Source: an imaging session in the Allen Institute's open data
# VIP interneurons on their second day with new pictures: four visual areas out of step

VIP interneurons in mouse visual cortex have two known ways of working. Unfamiliar pictures excite them. Well-learned pictures suppress them, and they become active in the pauses instead, above all when an expected picture fails to appear (Garrett et al., 2020). This session fell between those two states, on the mouse's second exposure to a set of pictures, and it showed both patterns at once.

Cells in the anterolateral area (AL) showed the pattern known for new pictures: they responded to a change of picture and lost activity when one was left out. Cells in primary visual cortex (V1) began the hour with no net response to a missing picture and developed a large one within about twenty minutes, without reward. Across all four areas recorded, nearly every cell was less active on average during two long-known pictures than during six recent ones. The same pictures, with the same history, thus drove VIP cells differently in different patches of this mouse's cortex.

## The cells and the experiment

VIP cells, named for the vasoactive intestinal peptide they make, are inhibitory neurons concentrated in the upper cortical layers. Their main targets are somatostatin interneurons, which inhibit the dendrites of pyramidal cells and also inhibit VIP cells in return. An active VIP cell is therefore thought to release nearby pyramidal cells from inhibition. Only VIP cells were recorded here, so everything said about their partners is inference.

A seven-month-old male mouse expressed the calcium indicator GCaMP6f in its VIP cells. Two-photon imaging followed 78 cells, about 11 times a second, at two depths in each of four areas: 33 in V1, 14 in the lateromedial area (LM), 17 in AL and 14 in the anteromedial area (AM). Depths ranged from 170 to 305 µm. Some of the dimmer cells may be branches rather than cell bodies. The focus also appears to have drifted: over the hour, 34 cells lost more than half their brightness while 14 gained more than half.

The mouse had been trained to lick when a picture changed, but on this day the spout was withdrawn. For an hour a natural picture flashed for 0.25 s every 0.75 s, with grey in between. The picture changed 354 times, typically after 12 flashes, and 203 flashes were omitted. Five minutes of grey screen came before and after, followed by ten showings of a short film. The mouse ran for 90% of the picture hour.

Six of the eight pictures, called recent here, had been seen in one earlier session. Two, called old, are taken to have been carried over from training. That assignment comes from the design of the Allen picture sets and is not recorded in the session itself. Activity is given as percent fluorescence above a cell's slow baseline, differences as percentage points, and uncertainties as standard errors.

## Almost every cell is quieter during the two old pictures

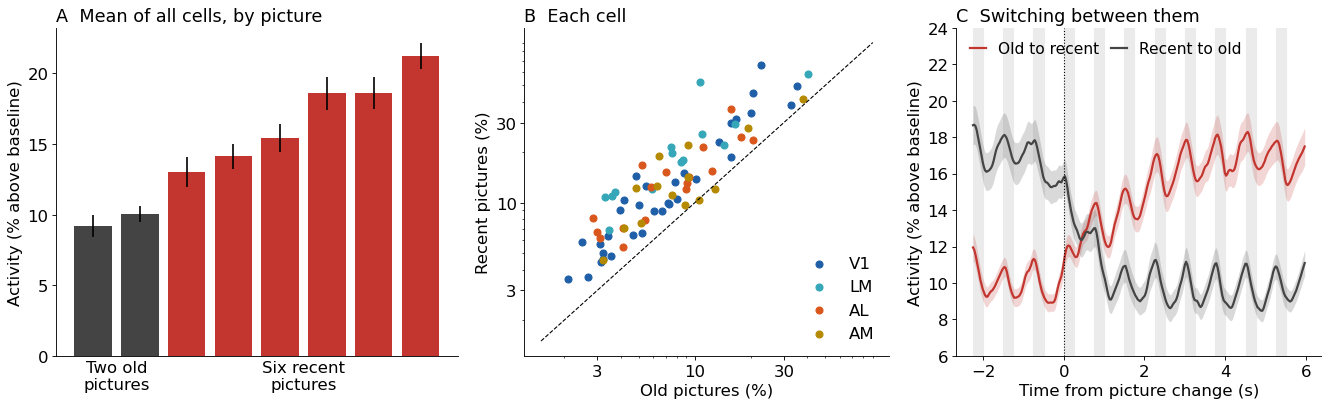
Each picture held the population at its own level for as long as it kept repeating (grey bands in the figures mark flashes). The two old pictures gave the two lowest levels, 9% and 10%, while the six recent ones gave 13% to 21%. Of the 78 cells, 75 were significantly more active during recent pictures and none during old ones. No cell had an old picture as its favourite. The contrast was greatest in LM, at 23% against 10%.

Behaviour does not account for this. The mouse did run faster during some pictures than others, but its mean speed was similar for old and recent ones, 16 and 15 cm/s. The difference of about 7 points survived allowance for speed, pupil size, gaze, brain motion and drift, and was all but absent from the tissue around the cells.

The cells also distinguished the recent pictures from one another. Their joint activity identified the picture in 87% of held-out runs of repeats, where chance is 12.5% and behavioural measures reached 14%. Preferences were local. All 17 AL cells favoured one of the same two pictures, while 11 of the 14 LM cells favoured one of two others. Among the recent pictures, preferences correlated at about 0.2 between cells of one area (most strongly in AL, and not in AM) and not at all, on average, between areas.

A likely mechanism is that VIP cells pool input from nearby pyramidal cells, which gives them the preferences of their patch of cortex, while familiar pictures recruit extra inhibition. Somatostatin cells in V1 are known to become more active as a stimulus becomes familiar (Hayden et al., 2021). The weakness of the case is that there were only two old pictures. Any given pair would rank lowest by chance one time in 28, and these two may simply be poor stimuli for VIP cells.

## V1 and LM fill the pauses, while AL and AM mark the changes

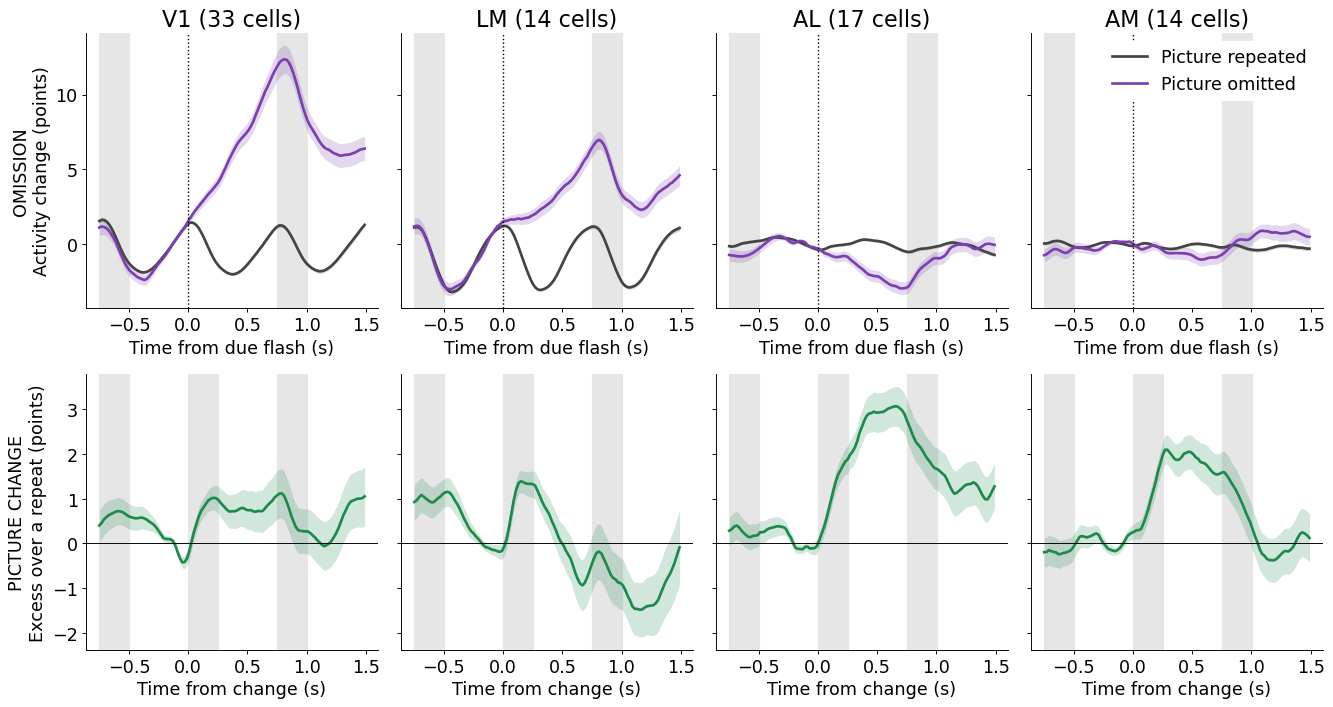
Each repeated flash pushed activity down in 23 of 33 V1 cells and 13 of 14 LM cells. They recovered during the grey, and their inferred firing was nearly four times higher late in the pause than during the picture. Firing in the pause was three times stronger after a recent picture than after an old one. Much of these cells' preference for recent pictures was thus expressed when the screen was blank. Flashes also suppressed about half the AM cells, but in AL they suppressed none and excited about half.

When a flash was omitted, the climb in V1 and LM carried on until the next picture cut it off. Activity rose 9.8 ± 0.8 points above that of an ordinary cycle in V1, significantly in 28 cells, and 4.9 ± 0.5 points in LM, significantly in 7, one of which supplied about half the total. AL did the opposite. Its activity fell by 2.3 ± 0.4 points. Nearly all its 17 cells leaned that way, 7 significantly. AM was mixed: one cell rose and three fell.

A change of picture reversed the ranking. It raised activity in 10 of 17 AL cells and 7 of 14 AM cells, by area averages of 2.3 and 1.9 points, reaching half its height in under 0.2 s. Over the same interval five V1 cells and three LM cells were raised, and the averages of both areas were near zero. These two areas did show a brief early bump of about one point, but it followed a dip of similar size and is less secure. Cells that responded more to omission responded less to change (rank correlation about −0.4), though this was mostly a difference between areas rather than between neighbours.

The response came mainly from changes to recent pictures, which raised AL and AM by about three points and V1 and LM by about one. Changes to old pictures lowered activity on average. Yet the 12 changes from one old picture to the other did raise AL activity, by 2.9 ± 1.0 points, so change itself may count as well as novelty.

Earlier work on familiar pictures found similar omission responses in V1 and LM (Najafi et al., 2025). The split seen here lies between those areas and the two more anterior ones. One reading is that a picture both excites VIP cells and, through somatostatin cells, inhibits them, with inhibition winning in V1 and LM and excitation winning in AL. Whether AL is slower to become familiar or is always built this way cannot be told from one day. The imaged patches may also have viewed different parts of the screen.

## The V1 omission response develops during the session

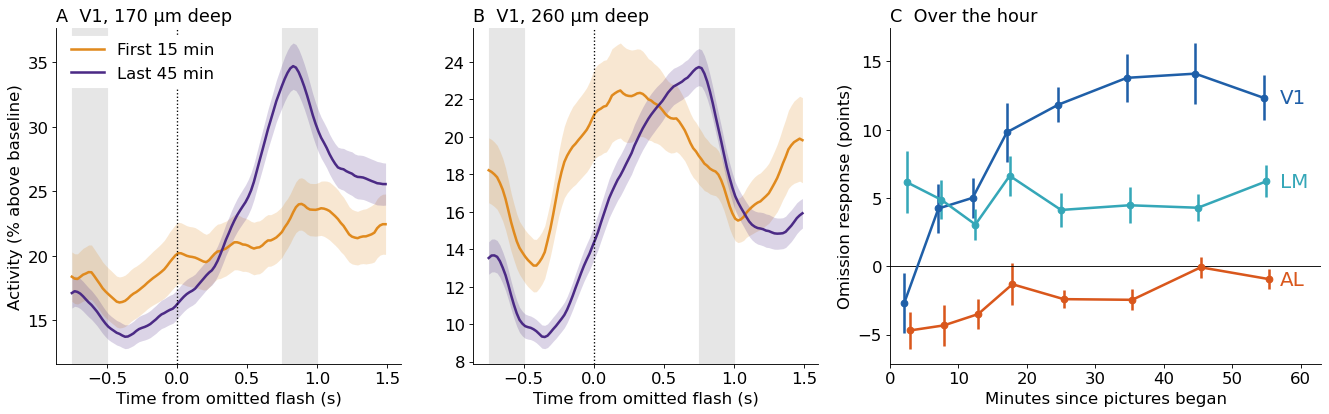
The hour's average hides the most unexpected result. During the first 15 minutes, V1's omission response was 2.0 ± 1.2 points and only 5 cells showed one. During the remaining 45 minutes it was 12.5 ± 0.8 points and 31 of 33 cells showed one. It approached its plateau with a time constant of about 10 minutes (95% interval 6 to 16). Excitation by the pictures faded over the same period. Seven of the 20 shallow V1 cells rose with each flash in the first five minutes, two did so in the next ten, and none did afterwards.

The drifting focus does not explain the growth, which appeared in V1 cells that dimmed, held steady or brightened. LM, imaged at the same time, responded from the outset and hardly changed, at 4.6 points early and 5.1 late. At matched pupil size during running, V1's response still went from about 2 to 11.6 points. AL moved in the same direction as V1 without crossing over. Its omission dip shrank from 4.2 points in the first quarter of an hour to 0.8 in the last, more than the dimming of its cells would explain. Its response to changes, once that dimming was allowed for, showed no clear decline.

It is tempting to conclude that V1 was learning the six recent pictures. One result argues against so simple an account: the response to omissions of the two old pictures grew just as much, from about 4 to 14 points, although these figures rest on only 12 and 28 omissions. Nor were omissions new to the mouse, which had met them in five earlier sessions. Part of what changed seems to be V1's treatment of the whole flashing sequence. A plausible guess is that the inhibition set off by each flash grows stronger or longer over the first minutes of stimulation, so that there is more to be released from when a flash is missing. This might recur at the start of every session.

## Some V1 cells rebound early, and slower ones stay up

V1 cells differed in timing, partly with depth. In the last 45 minutes, cells at 260 µm reached half their omission response a median of about 0.2 s after the missing flash was due. Cells at 170 µm took about 0.4 s, though the two groups overlapped widely. Individual cells kept their timing between alternate omissions (rank correlation 0.74).

The deeper cells also show one way the omission response grew. Early in the hour they already made a large rebound after each recent picture, but it had nearly peaked by the time the next flash was due, so omitting that flash added little. Later the rebound was delayed, and most of it could unfold only if the flash was missing. The midpoint of their inferred firing moved from just under 0.1 s after the due time in the first quarter of an hour to 0.35 s in the last. The shift was confined to recent pictures: after old ones the midpoint lay near 0.35 s from the start, so this part of the change could reflect growing familiarity. For these cells the omission response looks like a postponed after-response to the previous picture.

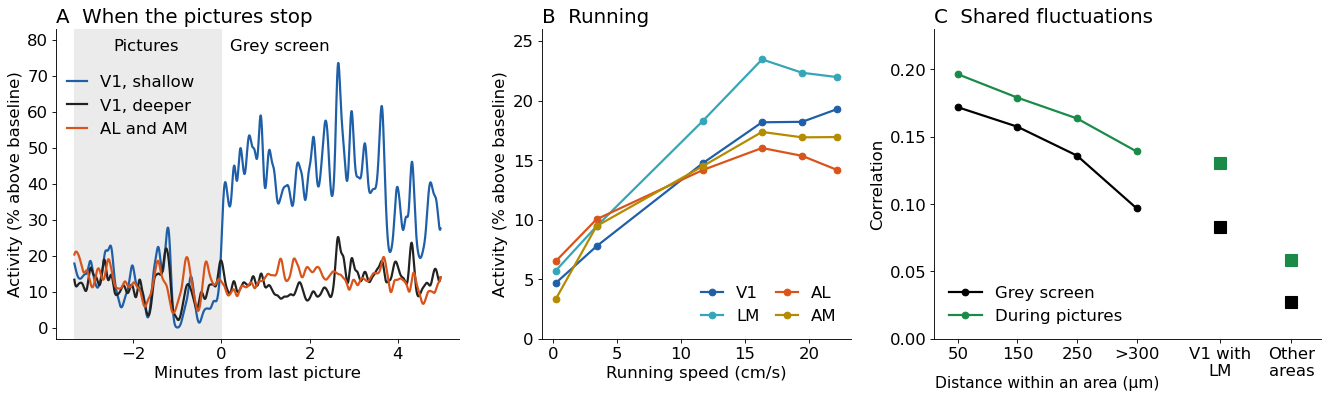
The end of the pictures was in effect an omission lasting five minutes. At matched running speed, all 20 shallow V1 cells became more active, 17 significantly, their mean rising from 14% to 39%, and the elevation lasted for minutes. The mean of the deeper V1 cells did not rise (12% to 11%), because falls in two strongly active cells cancelled mostly small rises in the other 11. One LM cell quadrupled its activity, and the other 13 rose from 18% to 25%. AL and AM changed by only about two points. At the start of the session, by contrast, the shallow V1 cells had been about as active on grey as during the first pictures, though the baseline was less stable then.

Timing predicted which cells stayed up. The later a V1 cell responded to a single omission, the greater its proportional rise on the long grey screen (rank correlation 0.8 across 28 responsive cells), and this held within each depth. Depth itself is probably no general rule, since a larger study found no significant difference in VIP omission responses between layers (Najafi et al., 2025).

A signal of surprise should fade when the screen stays blank. The slow, mostly shallow cells behaved instead like neurons with a steady drive that the pictures had been holding down. This agrees with the known suppression of VIP cells by high contrast (Millman et al., 2020), and with electrical recordings in which visual cortical firing ramps smoothly through the moment of an omission (Nitzan and Buzsáki, 2025).

## Recent pictures leave a trace for several seconds

Repetition had different effects in different areas. With recent pictures, inferred firing in LM was 40% higher on the fourth to sixth flashes than on the first, then fell back about halfway by the eighth to tenth. In AL and AM the first flash was the most effective, and firing had fallen by 38% and 35% by the eighth to tenth. V1 showed no clear trend. This fits a division in which AL and AM cells receive excitation that adapts, while LM cells escape from inhibition for a few seconds, but neither input was measured.

V1 cells instead carried over something of the previous picture. On the third to fifth flashes of any picture, they were 3.4 ± 0.8 points more active if the preceding picture had been recent than if it had been old. The picture still to come had no such effect, and AL showed no carry-over at that delay. The trace was gone by the eighth flash, about five seconds after the change. Slow clearance of calcium probably contributes, although inferred firing showed the same effect less reliably.

## Running is nearly necessary, but not sufficient

The mouse stood fully still for only 141 s of the picture hour, and at those times most cells were close to silent, with the population at 4% against 17% during running. Running significantly raised 63 of the 78 cells. Activity grew with speed up to about 16 cm/s and then levelled off. V1's omission response persisted at about half strength in the few omissions at rest, carried mainly by the deeper cells.

One AL cell ran against the trend, more than doubling its activity when the mouse stopped. A molecular type of VIP cell that prefers rest has been described in V1 (Bugeon et al., 2022), but this cell's type is unknown.

The film showed the limit of running's influence. Population activity was 35% on the first showing, 10% on the third and 7% on the tenth, while running speed nearly doubled from 15 to 28 cm/s. It recovered briefly when the mouse set off again after a rest. The pupil also narrowed, so the decline could reflect waning arousal as well as adaptation to the film. Locomotion, probably acting through acetylcholine, seems to permit VIP activity without fixing its amount.

## Without a stimulus, fluctuations are mostly local

A shared dependence on running might suggest that VIP cells relay one signal across the cortex. On the grey screen, however, where the mouse ran almost without pause, the fluctuations left after allowing for speed, pupil size and brain motion were mostly local. Cells in the same area correlated at 0.14 on average, and cells in different areas at 0.04. V1 and LM, the two areas that filled the pauses, were the most closely linked, at 0.08 against 0.03 for other pairings. Within an area, correlation fell from 0.17 for cells less than 100 µm apart across the cortical surface to 0.10 beyond 300 µm. Depth mattered little: pairs in one imaging plane correlated at 0.15, and pairs at different depths at 0.13.

The same pairs fluctuated together during the pictures, after the average response to each picture was removed. The two patterns of correlation matched at 0.62, compared with 0.35 expected from imaging plane alone. Coupling between areas rose to 0.07 during the pictures. Similar picture preferences were only a weak guide to which neighbours fluctuated together on grey (0.1 to 0.2). Shared input from local pyramidal cells, fading over a few hundred micrometres, is a plausible explanation.

## What this session adds

These observations come from one mouse on one day, with one patch of cortex per area. They show that VIP cells in neighbouring visual areas can respond to the same missing picture with opposite signs, and that V1's response can develop over minutes of passive viewing. They suggest that each area strikes its own balance between a drive tied to running and an inhibition tied to the pictures. If VIP cells disinhibit as they are thought to, pyramidal cells in V1 and LM were being released just before each picture arrived, and those in AL and AM just after it changed.

